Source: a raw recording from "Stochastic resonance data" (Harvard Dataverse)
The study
The authors patch-clamp isolated rabbit sinoatrial node (heart pacemaker) cells in perforated-patch current clamp, inject sine waves or noise of different amplitudes, and image calcium, to examine the role of stochastic resonance.

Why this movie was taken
It is one of forty calcium recordings, not selected for its content and possibly uneventful; some may be repeat trials on one cell. Left: calcium indicator fluorescence (dye not recorded), grey, fixed contrast, gamma 0.75. Right: same field as smoothed dF/F, black 0 to white 0.28, gamma 0.8, relative only; F is each pixel's slowly varying 25th percentile, floored at the field median. Movement or focus shifts also show in dF/F. 500 frames of 40 ms, 0-20 s, each averaging 4 camera frames at 100 frames/s (inferred rate), so faster changes are blurred. No stimulus 0-10 s (frames 1-250, baseline); 25 pA white-noise current through the pipette 10-20 s (frames 251-500), timing from the protocol and consistent with the voltage trace. No drug listed; voltage not shown; pixel size unknown. Other cells or debris may be in view. A straight horizontal step or fine grid in the background is probably a camera artefact; the stack may have been filtered in time.

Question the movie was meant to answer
Does calcium activity in the cell differ between the baseline and the noise-current period, and if so where, when and how?

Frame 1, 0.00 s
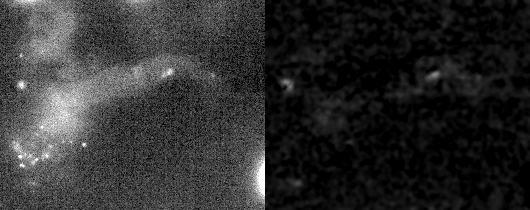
The subject is a pacemaker cell isolated from the rabbit sinoatrial node, a slender, bent spindle that tapers into an arm and lies against a broader, brighter mass holding steady puncta. In such cells, known from other work, ryanodine receptors on the sarcoplasmic reticulum release local puffs of calcium during diastole, larger and longer late in the cycle (PMC3695077). The sodium-calcium exchanger turns that calcium into inward current, which together with HCN and calcium channel currents brings the membrane to threshold. L-type channels then open and trigger a cell-wide calcium transient, and SERCA refills the store. Some isolated cells fire rarely or not at all, although local releases can persist. The experiment will ask whether noise current, from 10 s, helps weak depolarizations reach threshold and so changes this calcium activity.

At this first baseline moment the cell is not in a cell-wide transient: dF/F is near background over most of the spindle. The exception is a small spot in the arm, over an organelle already bright in raw fluorescence. Its paired dark and bright edges mean a slightly displaced dye-loaded organelle rather than a local release. Whether the brighter mass is a neighbouring cell, part of this one or debris cannot be told from one frame, nor can whether the cell is dormant or between beats.

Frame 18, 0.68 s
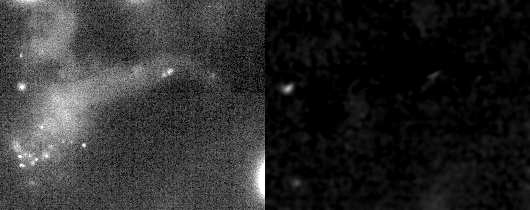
The cell is not dormant: without injected current it produces a cell-wide calcium transient, so it has probably fired a spontaneous action potential. The arm brightens faintly by 0.12 s. By 0.24 s calcium is higher and uneven, strongest at one edge of mid-cell, as expected if clustered ryanodine receptors release just before the beat. By 0.32 s the rise spans the whole spindle, probably because L-type current triggered release along its length. Calcium peaks at 0.36-0.40 s, is already falling at 0.44 s and is almost gone by 0.56 s, consistent with reuptake by SERCA and extrusion by sodium-calcium exchange. The beat is about 0.14 s wide at half height. At 0.68 s the cell is back at its diastolic level.

The puncta-rich mass does not join the transient, so the active cell is the slender spindle and the mass is probably a neighbour or debris. A slight brightening of its centre with the beat is probably light scattered from the spindle across it.

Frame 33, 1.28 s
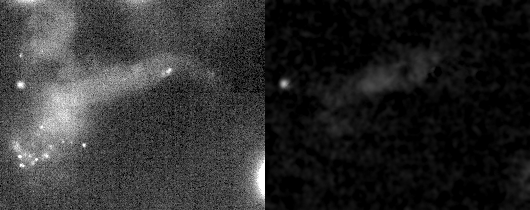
The pacemaker cell completes a quiet diastole and fires again without injected current, so it is beating spontaneously. Calcium stays near its diastolic level through 0.96 s. At 1.04 s a strong patch appears at the same mid-cell edge that led the first beat, with a weaker rise spreading around it, and by 1.08 s the whole spindle is filling. This is probably a ryanodine-receptor cluster releasing just ahead of the action potential, and its calcium may help reach threshold through sodium-calcium exchange. The rest of the cell then rises almost together, which suits L-type channels opening along the membrane better than a slowly spreading wave. The peak at 1.12 s comes about 0.75 s after the first, or 80 per minute, though one interval says nothing about regularity.

Calcium falls from 1.20 s and is nearly gone by 1.28 s, as expected from SERCA and sodium-calcium exchange. The faint remainder lies mid-cell while the tapered ends are clear, possibly because thin ends have more membrane per volume, or simply because they give less signal. The bright organelles shift during the beat, suggesting weak contraction. The puncta-rich mass shows no beat of its own.

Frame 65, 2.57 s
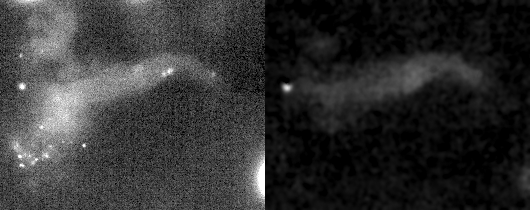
The spindle-shaped cell goes about a beat and a half's time without firing and instead releases calcium locally three times, still without injected current. At 1.48 s its signal is below the surroundings, consistent with SERCA and sodium-calcium exchange having cleared the beat. From 1.52 s the mid-cell edge site releases strongly, about 0.4 s after the 1.12 s peak. By 1.60 s calcium is spreading from it, and by 1.68 s a second site toward the broader end fires. This looks like a local wave carried by calcium-induced release between neighbouring ryanodine-receptor clusters, a behaviour described in these cells (PMC11592670).

The mid-cell site fires again near 1.96 s, and a weak glow spreads along the strip and fades by 2.3 s. No transient of beat size follows either release, so the local activity failed to trigger an action potential. A third release at 2.44-2.48 s does run into a rise along the whole spindle by 2.57 s, the start of a beat. The releases recur about every 0.4-0.5 s, so the calcium stores seem to cycle faster than the cell fires.

The neighbouring mass brightens slowly over this interval, at 1.48 s while the spindle is dark, more likely through drift or focus than its own beat.

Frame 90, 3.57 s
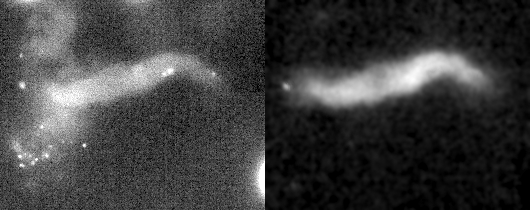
The pacemaker cell completes one beat, releases calcium locally during the following diastole and then ramps slowly into another, still without injected current. The faint rise at 2.57 s peaks as a strong whole-spindle transient at 2.65 s, is falling by 2.73 s, and is cleared by 2.89 s. From that quiet state the mid-cell edge site releases at 3.01-3.05 s, again roughly 0.4 s after the peak and most likely through ryanodine receptors. By 3.25 s that site is dark, with weak glows on either side, so release may have left it refractory while neighbouring sites fired.

Calcium then climbs gradually along the spindle from about 3.25 s through 3.41 s and reaches its peak at 3.57 s, a longer foot than the earlier beats had. The sequence fits many small late-diastolic releases feeding sodium-calcium exchange current, but voltage is unseen, so causation is unproven. The peaks are about 0.92 s apart. This transient is roughly a fifth smaller than the one before, perhaps because the ramp had already spent some store calcium.

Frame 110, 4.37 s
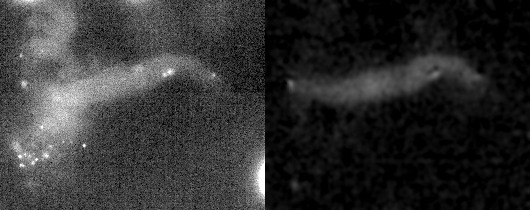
The pacemaker cell finishes one beat, rests and fires again without injected current. Most of the calcium from the 3.57 s beat is gone by 3.69 s, and the spindle is darker than its surroundings by 3.85 s, showing SERCA and sodium-calcium exchange keeping pace with each release. By 4.09 s the strip has drifted back toward background. At 4.13 s the mid-cell edge site releases strongly, with weaker patches toward the broader end and near the arm's tip. By 4.17 s these are merging into a rise along the whole cell, and the beat peaks at 4.25-4.29 s.

No release comes before 4.13 s in this diastole, so here the first visible release, about 0.55 s after the peak, leads straight into a beat. This fits several ryanodine-receptor sites firing together and adding enough exchanger current to reach threshold, alongside HCN and calcium channel currents, though the order alone cannot prove cause. The peaks are about 0.7 s apart, the shortest interval so far. Paired dark and bright edges at the arm organelle at 4.37 s show it displaced while calcium falls, suggesting contraction trailing the calcium peak.

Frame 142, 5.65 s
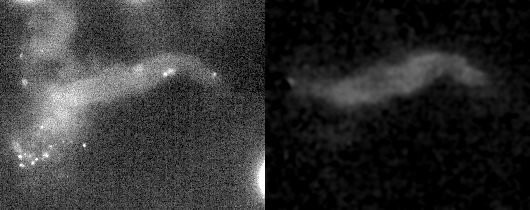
The pacemaker cell empties its cytosol of calcium, releases locally without firing, and only beats again after a long pause, still without injected current. By 4.57 s the spindle is darker than its surroundings, so SERCA and sodium-calcium exchange clear the beat within about 0.2 s, though relaxation movement may deepen the dip. At 4.65-4.73 s the mid-cell edge site releases strongly, roughly 0.4 s after the peak. The signal widens, and by 4.81 s the broader-end site is the brightest point, so release probably travelled from one cluster region to the next. By 5.01 s that site is quiet and a weak arm signal remains.

Calcium is weakly and evenly raised along the spindle from about 5.1 to 5.35 s, at about an eighth of beat size, and is low again by 5.45 s. No full transient occurs here, so this was release or calcium entry that failed to become a beat. The mid-cell site fires again at 5.57 s, and calcium is rising along the whole spindle at 5.65 s, the start of the next beat. Without voltage it cannot be said whether a small depolarization accompanied the failed phase.

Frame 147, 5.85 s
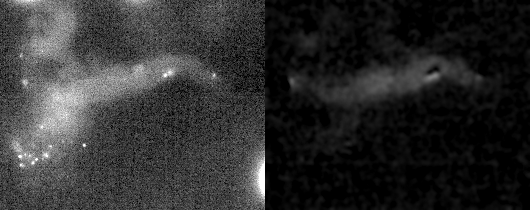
The pacemaker cell completes a spontaneous beat, and this interval resolves its time course. Calcium rises along the whole spindle almost at once, from faint at 5.65 s to near its peak at 5.69 s and maximal at 5.73 s, with all parts of the cell reaching half height within a single 40 ms frame. With no visible travelling front, this suits an action potential opening L-type channels and triggering ryanodine receptors along the cell, rather than a wave. Calcium starts to fall at 5.77 s and is nearly gone by 5.85 s, last in mid-cell, presumably through SERCA and sodium-calcium exchange. The transient is about 0.14 s wide at half height.

The arm organelle's paired dark and bright edges appear near the peak and sharpen as calcium falls, so contraction probably lags calcium and outlasts most of it.

The pause before this beat was about 1.5 s, twice the shorter intervals, and local release continued through it. The cell therefore fires irregularly while its stores keep releasing.

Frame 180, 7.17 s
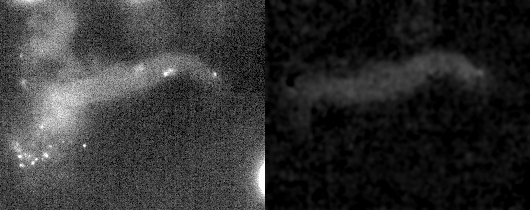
The pacemaker cell clears the 5.73 s beat and passes through a long diastole in which calcium is released repeatedly but no beat fires, still without injected current. By 6.09 s the spindle is darker than its surroundings, as expected after removal by SERCA and sodium-calcium exchange. The mid-cell edge site releases at 6.17 s, again about 0.4 s after the peak, and by 6.25 s weak calcium spreads toward the broader end and into the arm. A faint arm glow follows near 6.45 s, and the mid-cell site fires weakly again at 6.61 s. The cell is near background at 6.73 s.

A faint arm glow at 6.97 s is followed by a strong mid-cell release at 7.05-7.09 s, and this time calcium is raised evenly along the spindle by 7.17 s, the start of a beat. The releases come about 0.45 s apart, so the same ryanodine-receptor site seems to reload and fire three times within one electrical cycle. Only the last led to a beat, perhaps because the membrane had by then depolarized far enough. Such pauses would leave room for noise current to help, but voltage is needed to show how close the membrane was to threshold.

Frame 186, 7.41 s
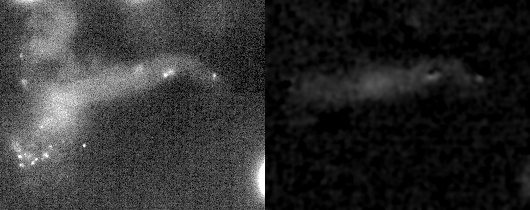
The pacemaker cell completes another spontaneous beat, and its upstroke has two speeds. Calcium climbs modestly and evenly along the spindle at 7.17 and 7.21 s, then jumps to its peak by 7.25 s and stays there at 7.29 s. The slow foot follows directly on the mid-cell release at 7.05-7.09 s, so it may be that release recruiting many small ryanodine-receptor sites, or early L-type entry, before the action potential triggers full release. Frame averaging and any temporal filtering could also stretch a single sharp rise. The main upstroke has no travelling front, so cell-wide electrical triggering still fits best for the beat itself.

Calcium drops steeply through 7.33 and 7.37 s, presumably by SERCA and sodium-calcium exchange, and at 7.41 s lingers faintly in mid-cell, as after the 5.73 s beat. The arm organelle is displaced most clearly during this fall and remains so at 7.41 s, supporting contraction that outlasts the calcium peak.

Peak to peak the last interval is about 1.5 s, one long pause rather than two cycles.

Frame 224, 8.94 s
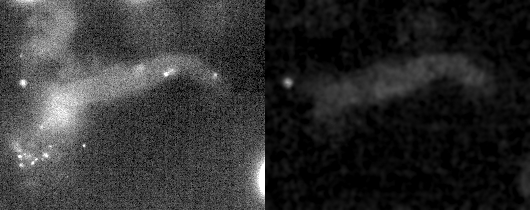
The pacemaker cell clears its last beat, releases calcium locally in two bouts without firing, and then begins another whole-spindle transient, still without injected current. At 7.62 s the spindle is darker than its surroundings, as after earlier beats. The mid-cell edge site releases strongly at 7.70 s, about 0.4 s after the peak. A patch in the arm follows at 7.82 s and one at the broader-end site near 7.94 s, as if release passed outward along the cell in both directions. These are quiet by 8.1 s.

At 8.26 s the mid-cell site fires again, and by 8.30-8.42 s calcium is weakly raised in the arm and toward the broader end while mid-cell fades. This is scattered diastolic release, spreading from a site that then falls silent, perhaps refractory. No beat follows either bout. At 8.94 s calcium is raised evenly into the tapered arm without clear organelle displacement or a leading mid-cell patch, which suits an early upstroke driven mainly from the membrane. The cell has gone about 1.65 s since its last peak without firing, the longest pause so far.

The point brightening beyond the cell's end persists and is bright in raw fluorescence too, so it is probably a particle coming into focus.

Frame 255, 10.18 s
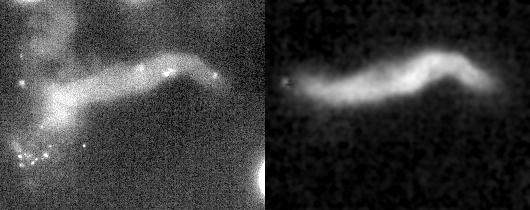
The pacemaker cell completes its last baseline beat, releases calcium locally in the following diastole, and then beats strongly just after noise current begins. The faint rise at 8.94 s was an early upstroke: calcium peaks at 9.02 s, and by 9.14 s it is falling with the arm organelle displaced. SERCA and sodium-calcium exchange clear the spindle by 9.34 s.

The mid-cell edge site releases at 9.54-9.58 s in an otherwise dark strip, and by 9.62-9.66 s weak calcium spreads toward the broader end and through the arm. It is gone by 9.78 s without a beat, and only a faint arm glow follows at 9.98 s. The same site fires again at 10.06 s and calcium spreads outward from it into a whole-cell rise that peaks at 10.18 s, about 1.16 s after the last peak.

The injected noise may have helped a late-diastolic membrane reach threshold. However, the local release leading this beat looks like those that led most baseline beats, and this interval falls within their range, so this single transient cannot show an effect.

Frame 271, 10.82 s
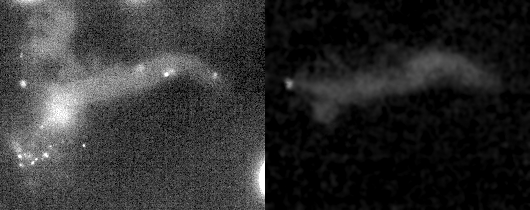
The pacemaker cell clears the first beat under noise current and fires another after an unusually short diastole. SERCA and sodium-calcium exchange empty the spindle by 10.38 s, and it is still dark at 10.50 s. At 10.58 s the mid-cell edge site releases, 0.4 s after the peak, and calcium then builds outward from it: the body is high by 10.62 s and the two ends follow about 60 ms behind mid-cell, an unusually staggered onset for this cell. The peak comes at 10.74 s. The 0.56 s interval is shorter than any at baseline, where the shortest is 0.68 s. Noise current may have pushed the membrane to threshold just as the usual early release fired, but one interval in an irregularly beating cell is only suggestive.

The transient is about two-thirds the size of most beats and slower, near 0.18 s wide rather than 0.14 s. Stores had less time to refill and ryanodine receptors to recover, and part of the signal may be release spreading from mid-cell rather than electrical triggering. At 10.82 s calcium is falling and the arm organelle shows little displacement, consistent with weaker contraction. The neighbouring mass brightens at its centre then, as its surround dims, so it is probably coming into focus.

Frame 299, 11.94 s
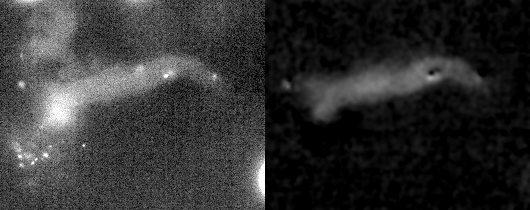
The pacemaker cell clears the weaker beat, carries a local calcium wave that does not become a beat, and then fires a strong whole-spindle transient under noise current. From 11.02 s the mid-cell edge site releases, 0.3 s after the peak. The signal moves toward the broader end, reaching it by 11.22-11.26 s, about a fifth of the cell's length in 0.2 s, while a weaker glow enters the arm. That slow, visible progress fits release passing between ryanodine-receptor clusters by calcium-induced release (PMC11592670), not an action potential.

By 11.30 s the whole strip is weakly raised, to about a quarter of a beat, and by 11.38 s only a rounded mid-cell glow is left. Its roundness may mean slower clearance in the nucleus, but no nuclear marker confirms this. The spindle is dark again by 11.5 s and the arm organelle barely moved, so this was not a beat.

Calcium rises weakly at 11.70 s, first in the arm rather than at mid-cell, and a full transient peaks at 11.82 s. At 11.94 s it is falling with the organelle displaced, suggesting contraction. The interval is 1.08 s, within the baseline range, so faster firing under noise is not established.

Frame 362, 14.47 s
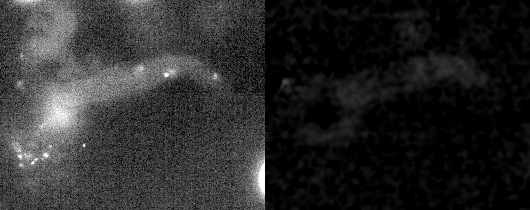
The pacemaker cell clears the 11.82 s beat and then fails to fire for the rest of this interval under noise current, while its calcium stores keep releasing. A weak patchy rise at 12.34 s comes and goes, the mid-cell edge site releases at 12.59 s, and the broader-end site follows at 12.91 s. Three weak rises then span the whole spindle, peaking at 13.15, 13.55 and 14.07 s. The first two start at the mid-cell site and fill the strip within about 0.1 s, and the cell returns close to its diastolic level after each. They reach only about a fifth of beat size and the arm organelle does not make its beat movement, so they are not missed beats.

The rises stay within the spindle, come and go within 0.3 s, and leave the background unchanged, so they are calcium rather than a focus shift. Several ryanodine-receptor sites may fire nearly together, or noise-driven depolarizations may open a few L-type channels along the membrane without triggering full release. The neighbouring mass, dark at its centre with a faint halo, changes far more slowly and is probably drifting in focus.

At 14.03 s a mid-cell oval is dimmer inside than at its rim, possibly a nucleus whose calcium lags the cytosol. A last weak, patchy signal remains at 14.47 s.

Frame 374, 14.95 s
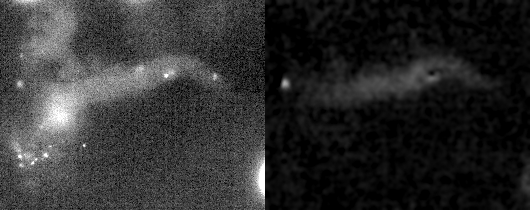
The pacemaker cell clears its weak calcium signal completely and then fires a strong beat, so it still beats under noise current, but only after the longest pause so far. The patchy calcium in the body and arm at 14.47 s fades to darker than the surroundings in mid-cell by 14.63 s. The arm organelle is not displaced at 14.47 s, so this was scattered local release rather than the tail of a beat.

At 14.71 s faint calcium appears from mid-cell into the arm, and by 14.75 s the whole spindle is rising, with broad high regions in the body, mid-cell and arm rather than one leading patch. The peak comes at 14.83 s, again suiting electrical triggering over a travelling wave. Calcium stays high at 14.87 s, most in the arm bend, and has mostly fallen by 14.95 s, while organelle displacement outlasts it. Width and size resemble baseline beats, so noise has not visibly slowed clearance or weakened release.

The interval since 11.82 s is 3.0 s, against at most about 1.7 s at baseline. Noise may have held the membrane where it fires poorly, or an irregular cell may simply have paused; one pause cannot decide.

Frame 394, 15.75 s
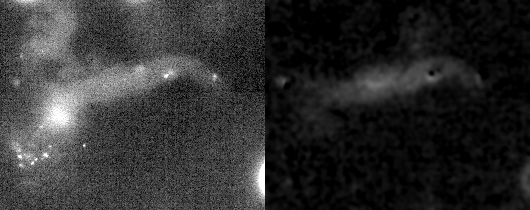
The pacemaker cell completes one full cycle under noise current: it clears calcium, releases some locally, clears again and beats strongly. The spindle is empty by 15.07 s, then a compact patch appears at the broader-end site at 15.23 s, about 0.4 s after the peak and probably from ryanodine-receptor release. Over the next 0.1 s the glow shifts from there into mid-cell, while the first site goes quiet by 15.35 s, so release probably travelled in the opposite direction from earlier local waves. The spindle is dark again by 15.47 s, so this release does not visibly run into the upstroke, although sodium-calcium exchange current could still have contributed.

Calcium begins to rise evenly along the spindle at 15.55 s with no leading patch, peaks at 15.63 s and is mostly gone by 15.75 s, last in mid-cell, with the arm organelle displaced. The onset suits a membrane-driven beat. The 0.8 s interval matches shorter baseline intervals and gives no sign of noise-driven acceleration.

The neighbouring mass has no transient of its own. It stays bright through the beat and dims afterwards, while the particle beyond the cell's end drifts slowly away.

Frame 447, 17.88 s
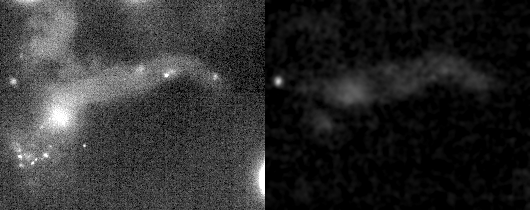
The pacemaker cell clears its last beat and then pauses for more than 2 s under noise current, with weak calcium rises and local releases but no beat. The mid-cell edge site releases faintly at 16.0 s. At 16.43-16.63 s calcium rises along the whole spindle, peaking at 16.55 s at about a quarter of a beat. A compact mid-cell release follows at 16.87 s, a second weak whole-spindle rise peaks at 17.27 s, and the mid-cell site fires slightly again near 17.7 s. The cell is dark or nearly so between these phases.

The weak rises reach all parts of the spindle, yet they are far below a beat and the arm organelle does not move with them. Neighbouring ryanodine-receptor sites may be firing nearly together, or noise may be depolarizing the membrane enough to open some L-type channels without full release. Either way, calcium activity continues at roughly 0.4 s spacing through a real pause in beating.

At 17.88 s the strip is faintly raised end to end, with a stronger rounded focus at the broader-end site, so local release may be merging with an early upstroke. The arm organelle is not clearly displaced, so contraction has probably not begun.

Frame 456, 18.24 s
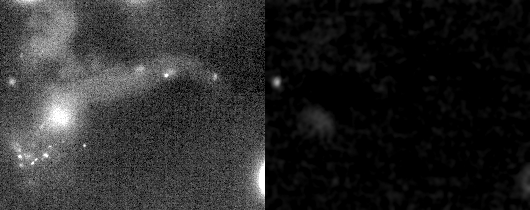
The pacemaker cell does complete a beat under noise current, which settles the doubt about 17.88 s. The faint strip with a focus at the broader-end site becomes a near-maximal transient along the whole spindle by 17.96 s. Local ryanodine-receptor release probably overlapped the start of the beat and may have helped it through sodium-calcium exchange. However, calcium is then strongest from mid-cell into the arm, away from that focus, and all parts reach half height within about one frame, so a wave spreading from it is unlikely and electrical triggering fits better.

Calcium is still near-maximal at 18.00 s, falls by 18.04 s, remains mainly in mid-cell at 18.12 s and is gone by 18.20 s, so clearance under noise matches baseline. The arm organelle's displacement grows as calcium falls and disappears by about 18.20 s, suggesting that contraction lags and relaxation follows within about 0.1 s.

The 2.3 s since the 15.63 s beat is a real pause, longer than any at baseline. A pause is the opposite of the faster firing that noise might be expected to bring, though the cell was irregular beforehand.

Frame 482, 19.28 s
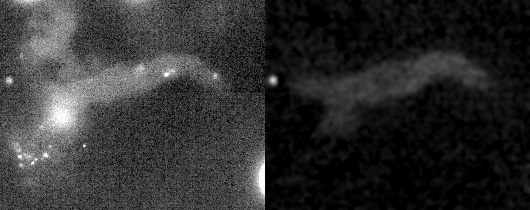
The pacemaker cell releases calcium locally, goes through a double weak rise, releases locally again and then begins another beat under noise current. A compact mid-cell patch at 18.38-18.42 s, about 0.4 s after the beat's peak, is probably ryanodine-receptor release and is gone by 18.60 s. At 18.68 s calcium is weakly raised along the whole strip, shrinking to an elongated mid-cell glow by 18.76 s. The mid-cell edge site then fires again at 18.84 s, and by 18.88 s calcium is raised along the strip once more, at about a fifth of a beat. No full transient occurs at either time, so these are releases or small calcium entries that failed to trigger a beat.

By 19.12 s most of the spindle is dark, but a new patch lies at the broader-end site. At 19.28 s calcium is moderately raised from tip to tip, strongest toward the arm rather than at that site, favouring electrical triggering over a wave. Without clear displacement of the arm organelle, this is probably an upstroke.

The pause since the last peak is already 1.3 s, within the range of baseline pauses. Local release looked similar there, but weak rises filling the whole spindle were smaller.

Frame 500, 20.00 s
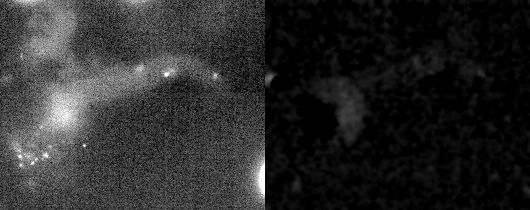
The pacemaker cell completes its last beat under noise current, empties, and then releases calcium unevenly as the recording ends. The even rise at 19.28 s was an upstroke: calcium peaks along the whole spindle at 19.36 s, is falling at 19.40 s, lingers faintly in mid-cell at 19.52 s and is gone by 19.64 s, so SERCA and sodium-calcium exchange clear it as fast as at baseline.

By 19.88 s two separate regions, toward the broader end and at the mid-cell edge, are raised, with a weaker signal in the arm; by 20.00 s almost all has faded. The rise reaches about a quarter of a beat, so several ryanodine-receptor sites probably fired together, about half a second after the beat, without triggering another. The neighbouring mass brightens on one side and darkens beside it, which suggests drift.

Across the recording the cell makes eight beats in the 10 s before noise and seven in the 10 s with it, similar in size and width apart from the weak, slow one at 10.74 s. Noise did not speed firing. Intervals were more scattered, with the shortest and the two longest under noise, and weak whole-spindle rises were larger and more frequent. These differences are suggestive in one short trial of an irregular cell.

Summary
This sinoatrial node cell beats spontaneously but irregularly. In such cells, HCN and calcium currents, with sodium-calcium exchange driven by local ryanodine-receptor release, bring the membrane to threshold. L-type entry then triggers release along the whole cell, and SERCA and the exchanger remove the calcium.

Here the slender spindle produced eight transients without injected current, peaking at about 0.38, 1.12, 2.65, 3.57, 4.25, 5.73, 7.27 and 9.02 s. Under noise it produced seven, at 10.18, 10.74, 11.82, 14.83, 15.63, 17.98 and 19.36 s. In most, all parts of the cell rose within about one frame, and the transient lasted about 0.14 s at half height (5.65-5.85, 17.96-18.20 s). An arm organelle moved as calcium fell in most beats, suggesting weak contraction. Between beats one site at the mid-cell edge released calcium again and again, in both periods, sometimes followed by a site toward the broader end (1.56-1.68, 4.69-4.81, 11.02-11.26 s). The brighter neighbouring mass shows no beat of its own; its slow changes reflect drift or focus.

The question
Yes in part, though not as faster firing. Beat number (eight against seven in 10 s) and beat size and width were similar, apart from one weak, slow beat at 10.74 s. Two differences stand out. First, intervals were more scattered: 0.68-1.75 s at baseline, but 0.56 s (10.18-10.74 s), 2.3 s (15.63-17.98 s) and 3.0 s (11.82-14.83 s) under noise. With so few intervals this could be chance. Second, weak rises spanning the spindle without a beat became larger and more frequent: eight reached about a fifth to a quarter of a beat (11.30, 13.15, 13.55, 14.07, 16.55, 17.27, 18.88, 19.88 s), and none at baseline did (largest near 2.0 and 8.38 s). They were confined to the cell, and the organelle made no beat-like movement, so they are calcium, not focus shifts or missed beats. Noise-driven subthreshold depolarization could cause them; so could releases left unused in long pauses. Another cell of this dataset, silent before a stronger noise current (recording 588), showed similar weak rises during it, which favours an effect. Voltage and repeated no-noise controls would settle it.

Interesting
First, the first local release came about 0.3-0.55 s after most beats, and in pauses releases recurred about every 0.4-0.5 s whether or not a beat followed (1.56, 1.96, 2.48 s; 6.17, 6.61, 7.09 s; 12.59, 13.07, 13.47 s). This looks like a calcium clock running faster than the cell fires, timed by store refilling and ryanodine-receptor recovery. I am fairly sure of the timing, less of its cause. Voltage with calcium imaging, before and after low-dose ryanodine, would test it.

Second, the mid-cell site visibly led most baseline beats (for example 1.04, 4.13, 7.09 s) and the first two under noise (10.06, 10.58 s), but none of the last five clearly. Later beats may have been triggered more by the membrane. The change does not fall at 10 s and the numbers are small, so my confidence is low to moderate. Alternating noise and rest in one cell would test it.

Third, calcium lingered in mid-cell as beats cleared (1.28, 5.85, 18.12 s), and a rounded glow there outlasted a local wave (11.38 s). A nucleus exchanging calcium slowly, as shown in rat ventricular cells (PMC6373492), could explain both, but so could greater thickness. I am sure of the lingering, unsure of its cause. A nuclear dye and confocal imaging would test this.

